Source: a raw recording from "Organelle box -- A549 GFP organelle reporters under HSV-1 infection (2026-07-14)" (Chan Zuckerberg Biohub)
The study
Live A549 human lung adenocarcinoma cells, each well carrying one GFP-tagged organelle marker, are left uninfected or given mCherry-tagged herpes simplex virus 1 (HSV-1) at MOI 3, and imaged every 3 h on a spinning-disk confocal. The collection pairs organelle reporters with label-free phase, DNA and virus signals.

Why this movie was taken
It is one of 32 infected fields (wells C5, D5) filmed with this marker; 18 uninfected fields (wells A5, B5) are the control. Nobody chose it for what it shows. Four panels of one field: top left, GFP-tagged PNPLA2, a marker for lipid droplets (maximum projection, possibly not the cells' whole depth); top right, phase reconstructed from brightfield, one plane; bottom left, the virus's mCherry, which fills infected cells, one plane; bottom right, Hoechst (DNA), one plane. Six frames at 0, 3, 6, 9, 12 and 15 h after virus was added; 0.351 µm per pixel. Cells can move, divide or detach unseen between frames. Fluorescence is shown at gamma 0.7 with fixed contrast; the brightest parts can saturate. No correction for bleaching, drift or focus.

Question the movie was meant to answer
Do the PNPLA2 signal, cell shape, nuclei and viral mCherry change over 15 h after virus is added, and if so when and in which cells?

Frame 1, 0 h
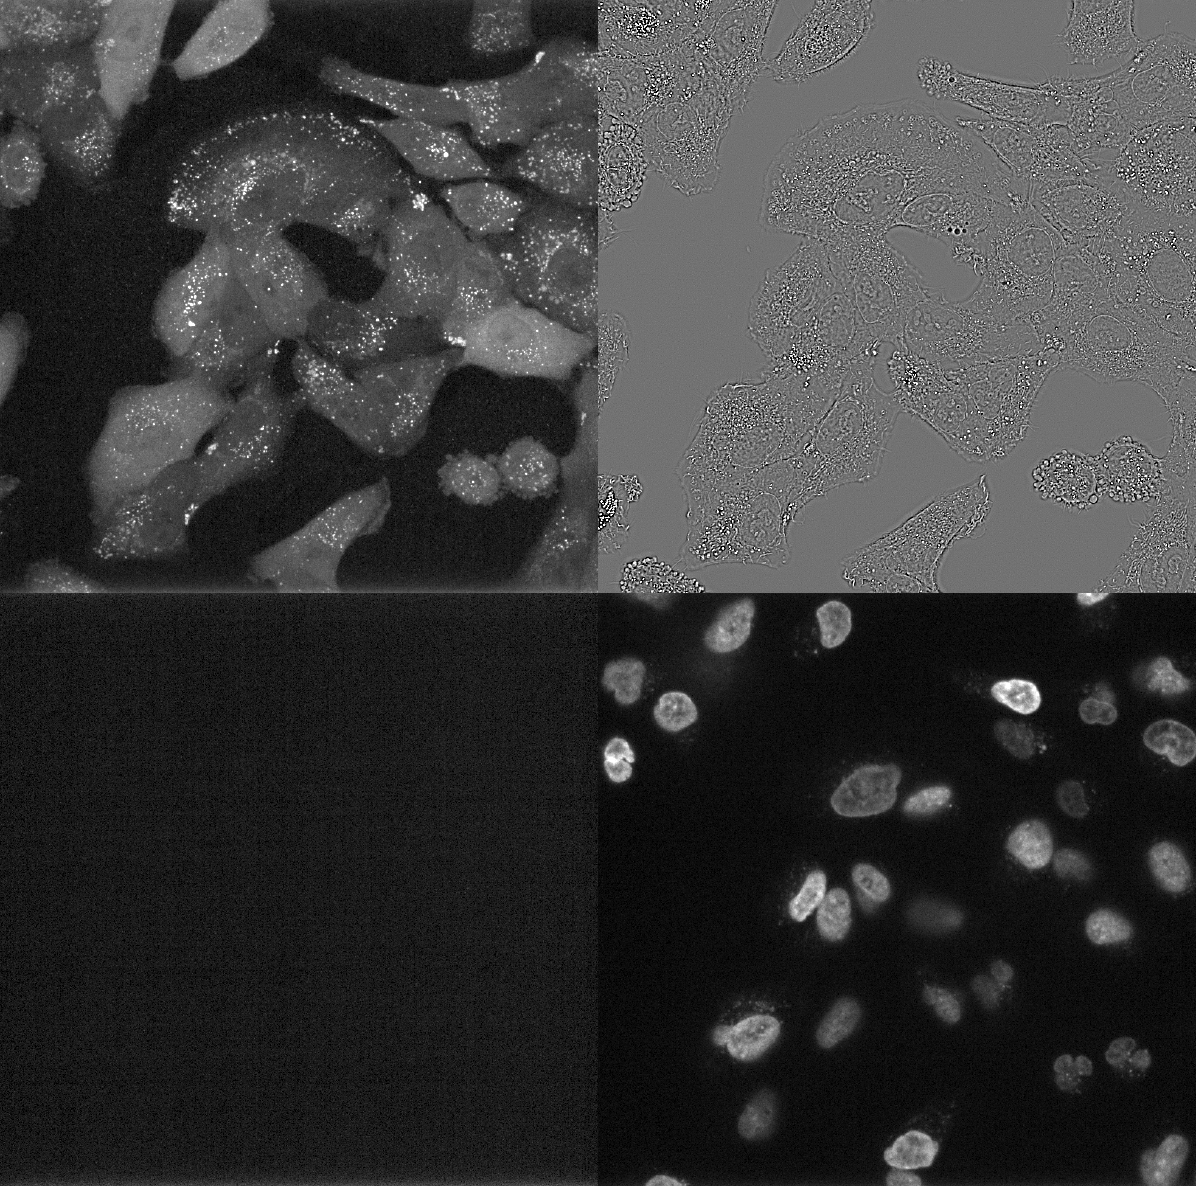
These A549 cells are at the very start of the experiment: virus has just been added, and no cell yet makes detectable mCherry, as expected before viral genes are expressed. PNPLA2, also called ATGL, is the lipase that starts triglyceride breakdown. It moves between the cytosol and the surface of lipid droplets, releasing fatty acids for energy and membrane synthesis. Both pools are visible here: bright puncta, clustered around nuclei in many cells and scattered to the margin of the broad fan-shaped cell, over a diffuse haze whose level differs between neighbours, probably because they express different amounts of the tagged protein.

Most cells are flat and adherent in a loose patch with open gaps, and most nuclei are smooth ovals with textured chromatin. A few are already irregular: two adjacent rounded, blebby cells have multilobed nuclei, which may mean failed division or early death, but at time zero this cannot be blamed on infection.

In other work, HSV-1 delivers its DNA to the nucleus, takes over transcription, builds replication compartments that displace host chromatin, and later rounds cells up. The experiment asks whether droplets, shape and nuclei change with mCherry, cell by cell; at MOI 3, most cells should receive virus, but not all simultaneously.

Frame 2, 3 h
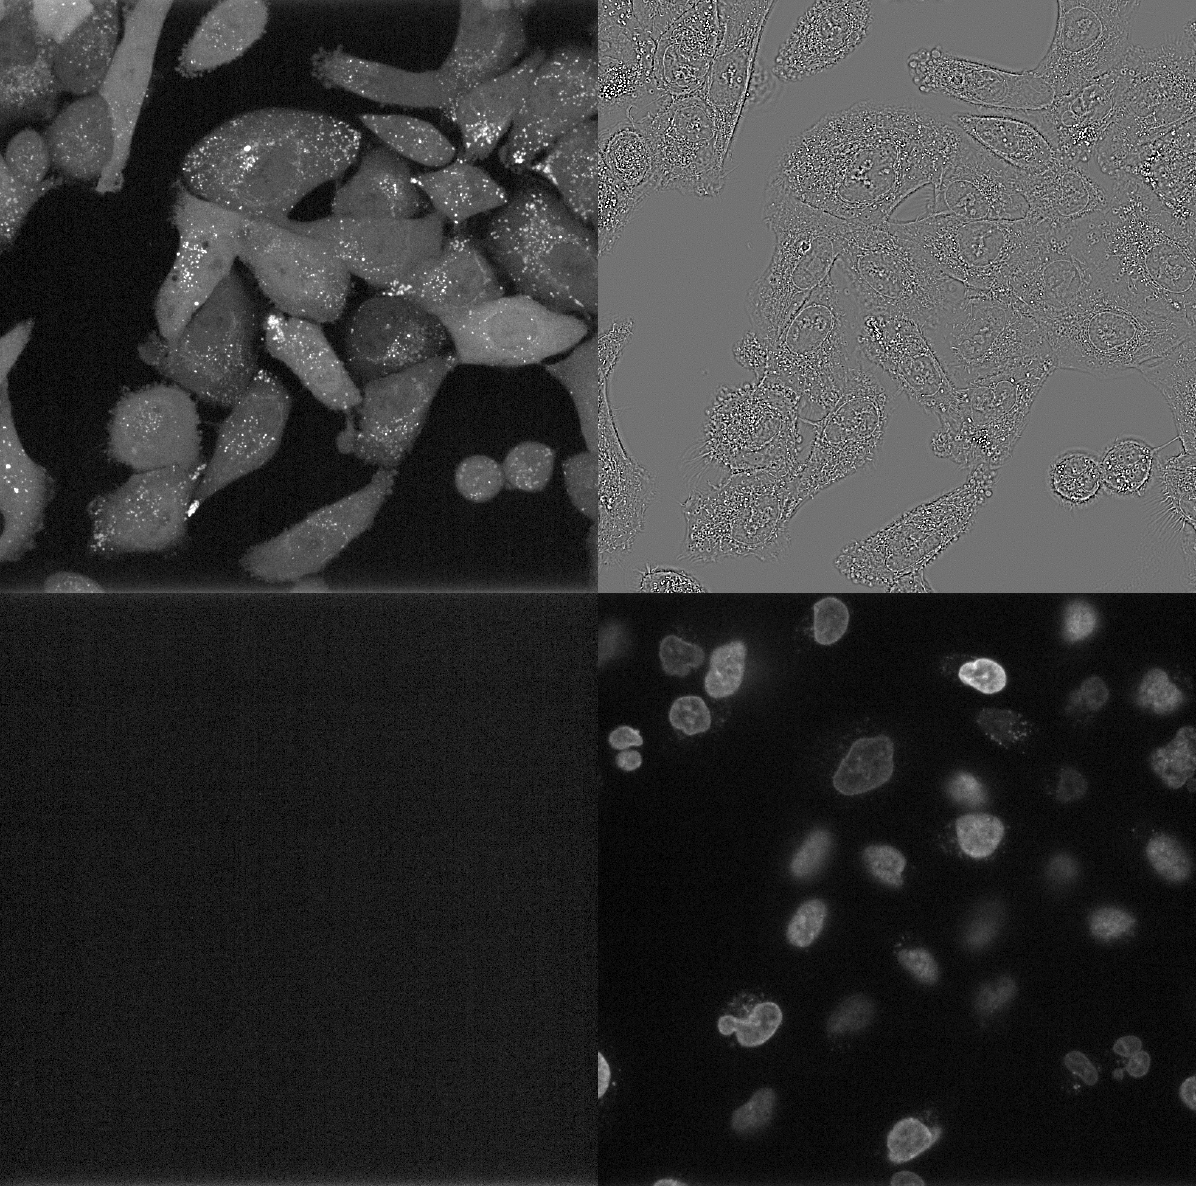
Some cells are pulling in their edges before any makes detectable mCherry. The broad fan-shaped cell has withdrawn its thin sheet into a compact oval. A cell at the lower left of the patch has rounded up, leaving spiky retraction fibres, and small blebs fringe several neighbours, so adhesion or actomyosin tension has probably shifted. Early viral gene expression could do this ahead of the reporter, but infection need not be the cause yet: cells here lost only a little of the area they cover (about 65% to 62% of the field), and two of three uninfected fields lost a similar or smaller amount over the same three hours while the third spread.

PNPLA2 puncta persist but look fewer or less contrasted in several cells, including the fan cell's former margin, over a stronger diffuse haze. The haze weakened in uninfected cells, so its rise here fits retracted, thicker cells better than lipase leaving droplets. Puncta also dimmed in uninfected cells, so the fading is no evidence of droplet loss.

Most nuclei remain oval, though a bud on one nucleus now stands out on a narrow neck. Focus varies too much to call fainter Hoechst viral remodelling. The two rounded cells keep lobed nuclei but have smoother surfaces, which weakens the early-death reading.

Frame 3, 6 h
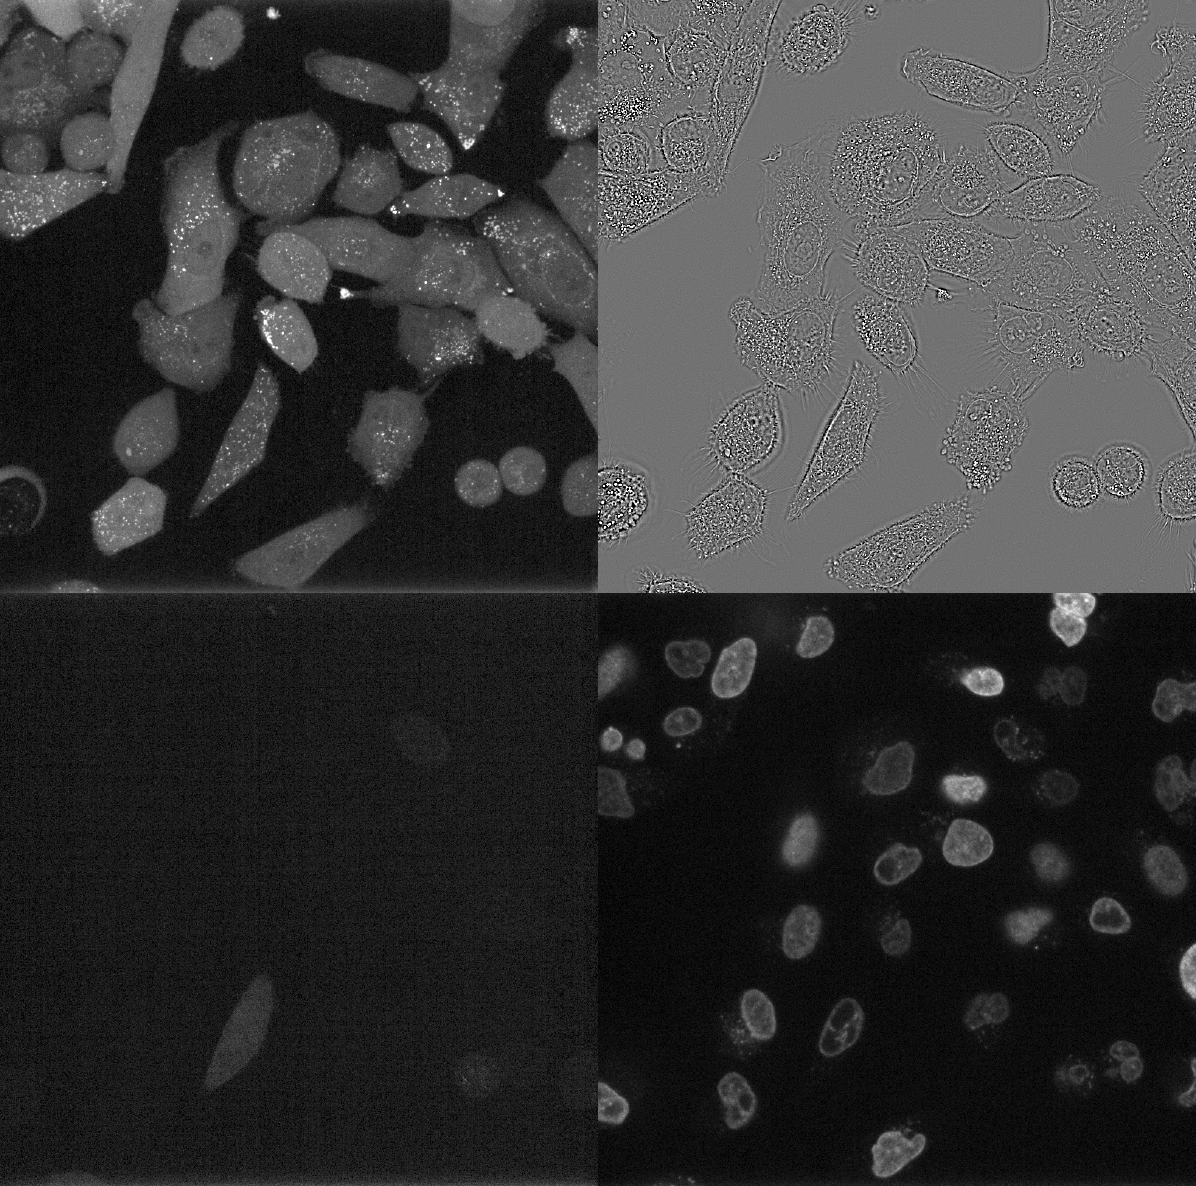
Viral gene expression has now become detectable in a minority of cells. The spindle-shaped cell low in the patch fills with mCherry most clearly, with fainter signal in a small oval cell near the top, one of the two early-rounded cells and a cell cut by the right edge. That this rounded cell makes reporter further weakens the early-death reading.

In the spindle cell's nucleus, Hoechst outlines a rim around large dark areas, as expected if replication compartments are pushing chromatin aside. A few nuclei without clear mCherry, including that of the compact PNPLA2-bright cell at the right, also have dark areas, so remodelling may precede detectable reporter, but nucleoli and sharper focus could explain them.

Retraction has spread through the patch: cells separate into compact bodies trailing fine fibres, mostly without mCherry. Cell cover falls to about 53% of the field, whereas uninfected cells keep spreading, so exposure to virus now looks the likelier cause. At the left edge, a round cell poor in PNPLA2 is bordered by a diffuse PNPLA2 crescent. Its outline and nucleus look whole, so the crescent is more likely a brighter neighbour pressed around it than a severely injured cell.

PNPLA2 puncta remain plentiful in the spindle cell, so early reporter expression does not require droplet loss. The retracted cell that had the budded nucleus keeps few puncta. The bud is no longer visible, possibly out of plane.

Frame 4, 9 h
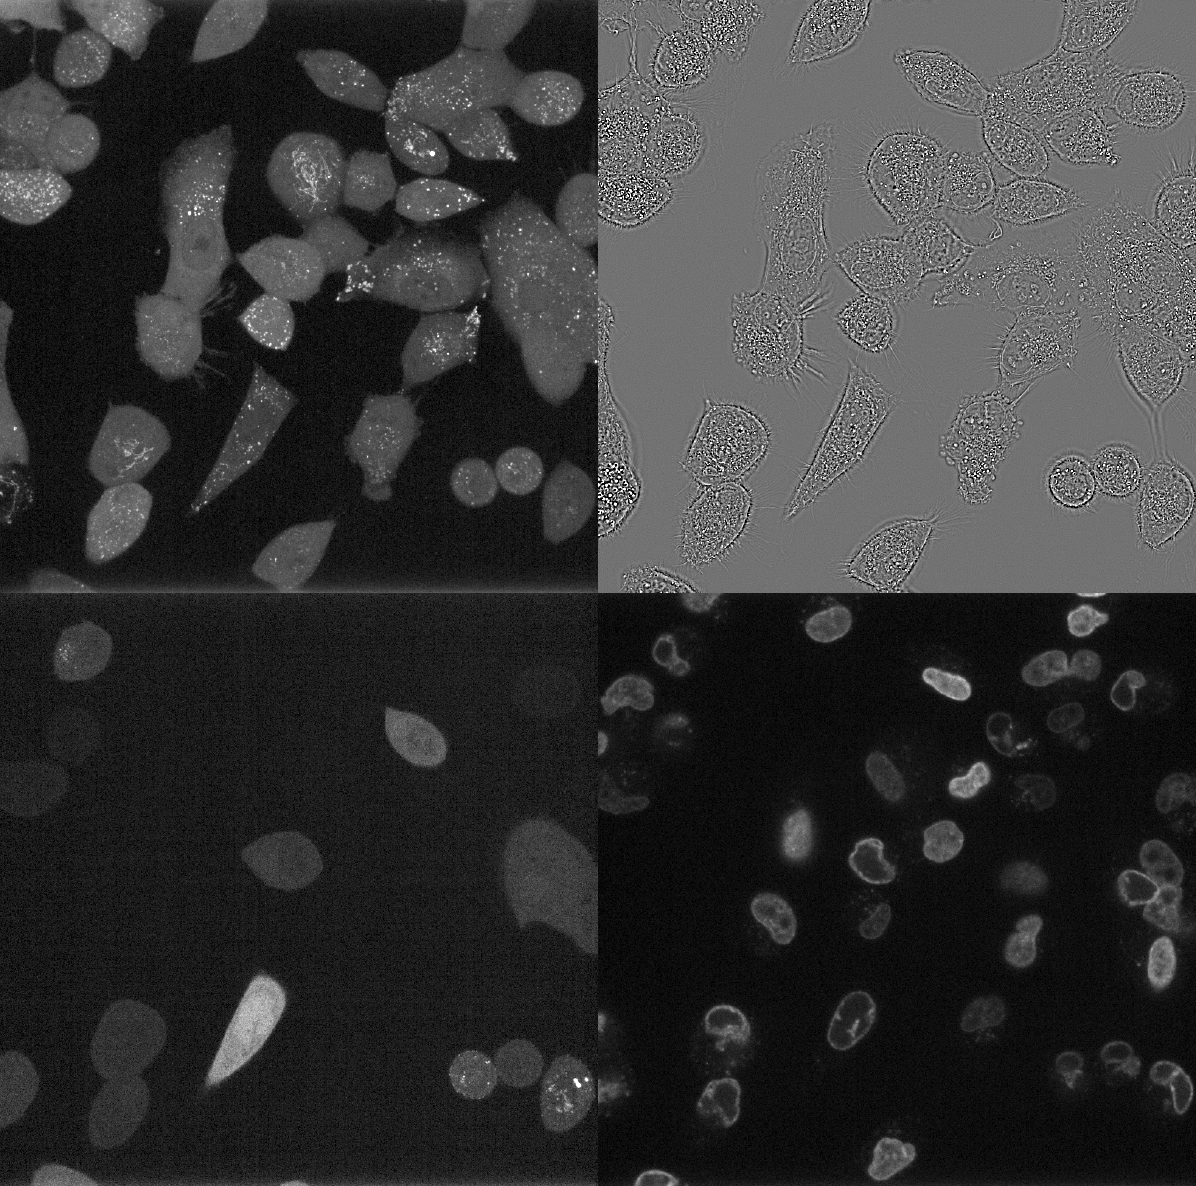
Infection has moved into a broad second wave: mCherry-filled cells now occupy about 16% of the field, against 3% at 6 h. The spindle cell and the oval cell near the top are much brighter, and fainter signal fills many others, including both early-rounded cells and the PNPLA2-poor round cell at the left edge. Staggered onset fits unequal viral doses and cell states.

Chromatin remodelling tracks this well. The central teardrop cell and the lowest of the lower-left cells had dark-centred nuclei but no clear mCherry at 6 h; both now express it, with Hoechst pushed into a rim. That favours replication compartments forming before detectable reporter, over nucleoli alone.

At the right, the compact PNPLA2-bright cell and its dimmer flat neighbour, separate at 6 h, have become one broad body with even PNPLA2 haze, and mCherry spreads over several clustered nuclei, one already rimmed. Mixing of their contents makes fusion probable, although overlap is not fully excluded. A tapered cell at its lower edge still excludes mCherry.

PNPLA2 has changed form in a few cells. Threads form a tangle beside or over the nucleus in the large round cell, which lacks clear mCherry, and also appear in a faintly positive lower-left cell and the left-edge cell. The oval cell gathers larger bright clumps. Threads may be membrane tubules or filament-associated protein rather than droplets. The spindle cell keeps its puncta, so strong reporter expression still does not require their loss.

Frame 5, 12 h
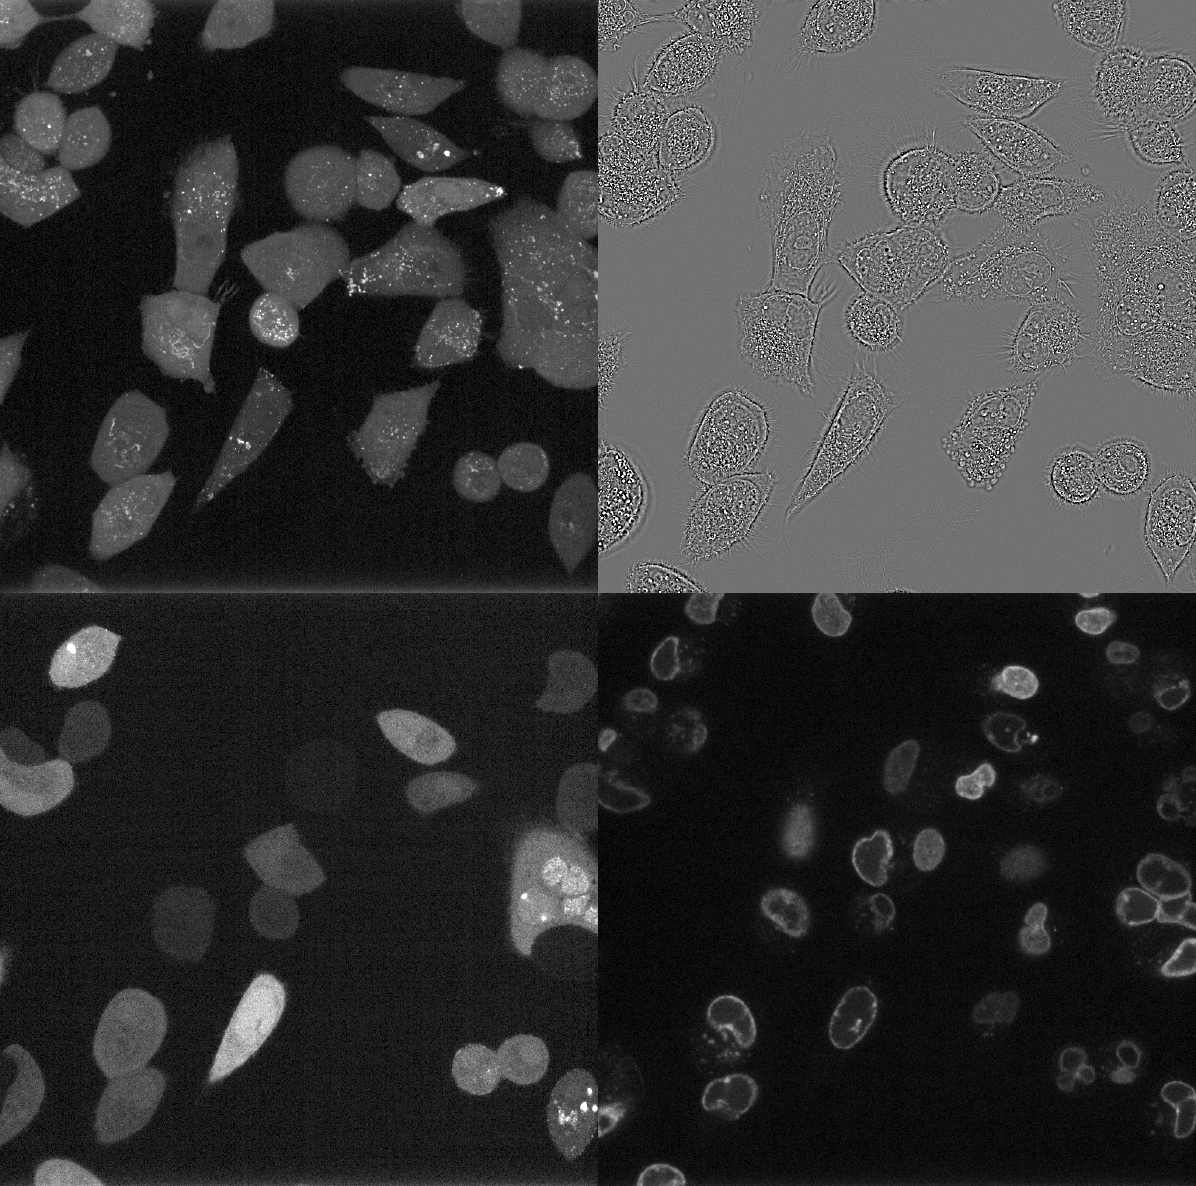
Infection now reaches most of the patch, though several cells still lack detectable mCherry. Early expressers brighten, while the bright-tipped cell below the oval cell becomes clearly positive, and the fibre-fringed cell left of centre, the small round cell below the teardrop and the large round cell become faintly so. The fibre-fringed cell's nucleus simultaneously gains dark areas inside a Hoechst rim, again linking chromatin displacement with viral expression.

At the right, one mCherry-filled cytoplasm surrounds several rimmed nuclei, at least two of them strongly mCherry-rich. With the earlier loss of the boundary between neighbours, this strengthens the case for a multinucleated cell, probably made by virus-driven fusion. Fusion is not general: the tapered cell at its lower edge keeps a sharp boundary and only weak mCherry, and the teardrop's overlapping neighbour remains negative.

PNPLA2 threads have faded from the large round cell, persist in the lower-left cell and appear in the fibre-fringed one, so this form can come and go within three hours. The oval cell keeps the bright clumps it had at 9 h, and the spindle cell now has a few larger bright ones beside its puncta. Droplet coalescence or clustering could explain this; wholesale loss does not. In infected fibroblasts, droplets enlarge transiently early in HSV-1 infection (PMC9262197), but clumps at this resolution cannot be equated with single large droplets.

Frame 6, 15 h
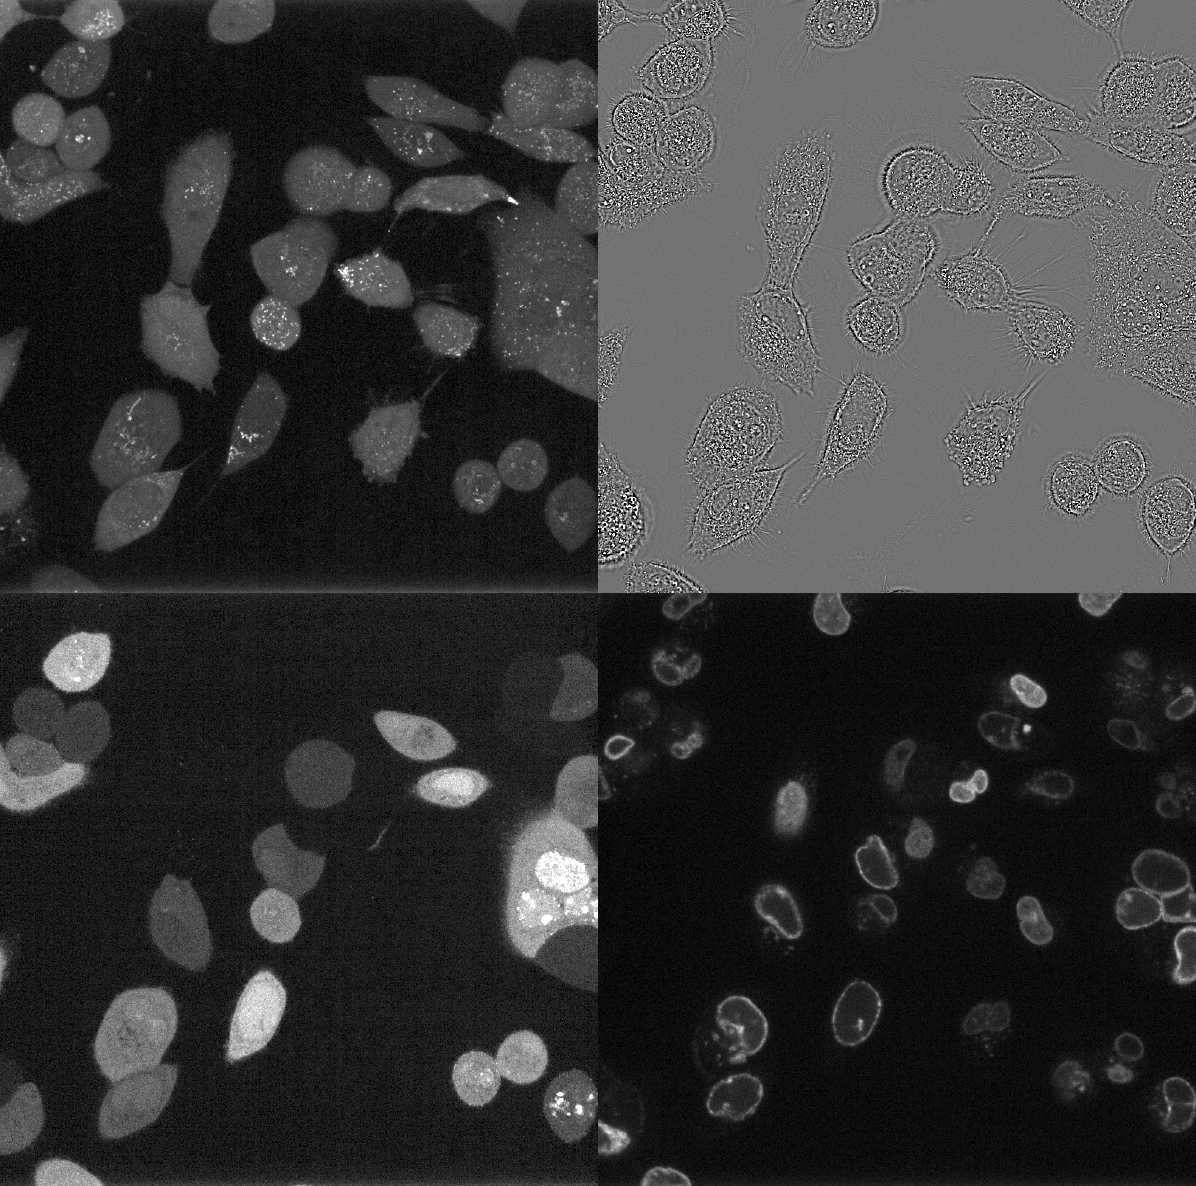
Infection is deepening, chiefly in cells already expressing viral genes. The bright-tipped cell below the oval cell brightens sharply, with mCherry concentrated in its nucleus and Hoechst now at the rim; the large round cell and the one below the teardrop also brighten. In the multinucleated cell, two mCherry-rich domains inside one nucleus have become a single mass nearly filling it, probably replication compartments coalescing as chromatin stays at the edge.

The broad cell beside the teardrop pair has collapsed into a compact body on long retraction fibres but remains mCherry-negative, as does the tall cell to the left. Contraction therefore still does not require detectable reporter. Cells now cover only about 39% of the field, while uninfected cells have spread to about 80% of theirs, so culture alone does not explain the contraction; signals from neighbours, early infection or something in the inoculum could.

PNPLA2 threads now appear in the spindle cell, nine hours after its mCherry became detectable, and become coarser in the lower-left cell while fading from the fibre-fringed one. Their appearance therefore follows no fixed delay after reporter onset. The oval cell keeps bright clumps, rearranged and less intense, while the small round cell keeps abundant puncta: droplet responses differ by cell.

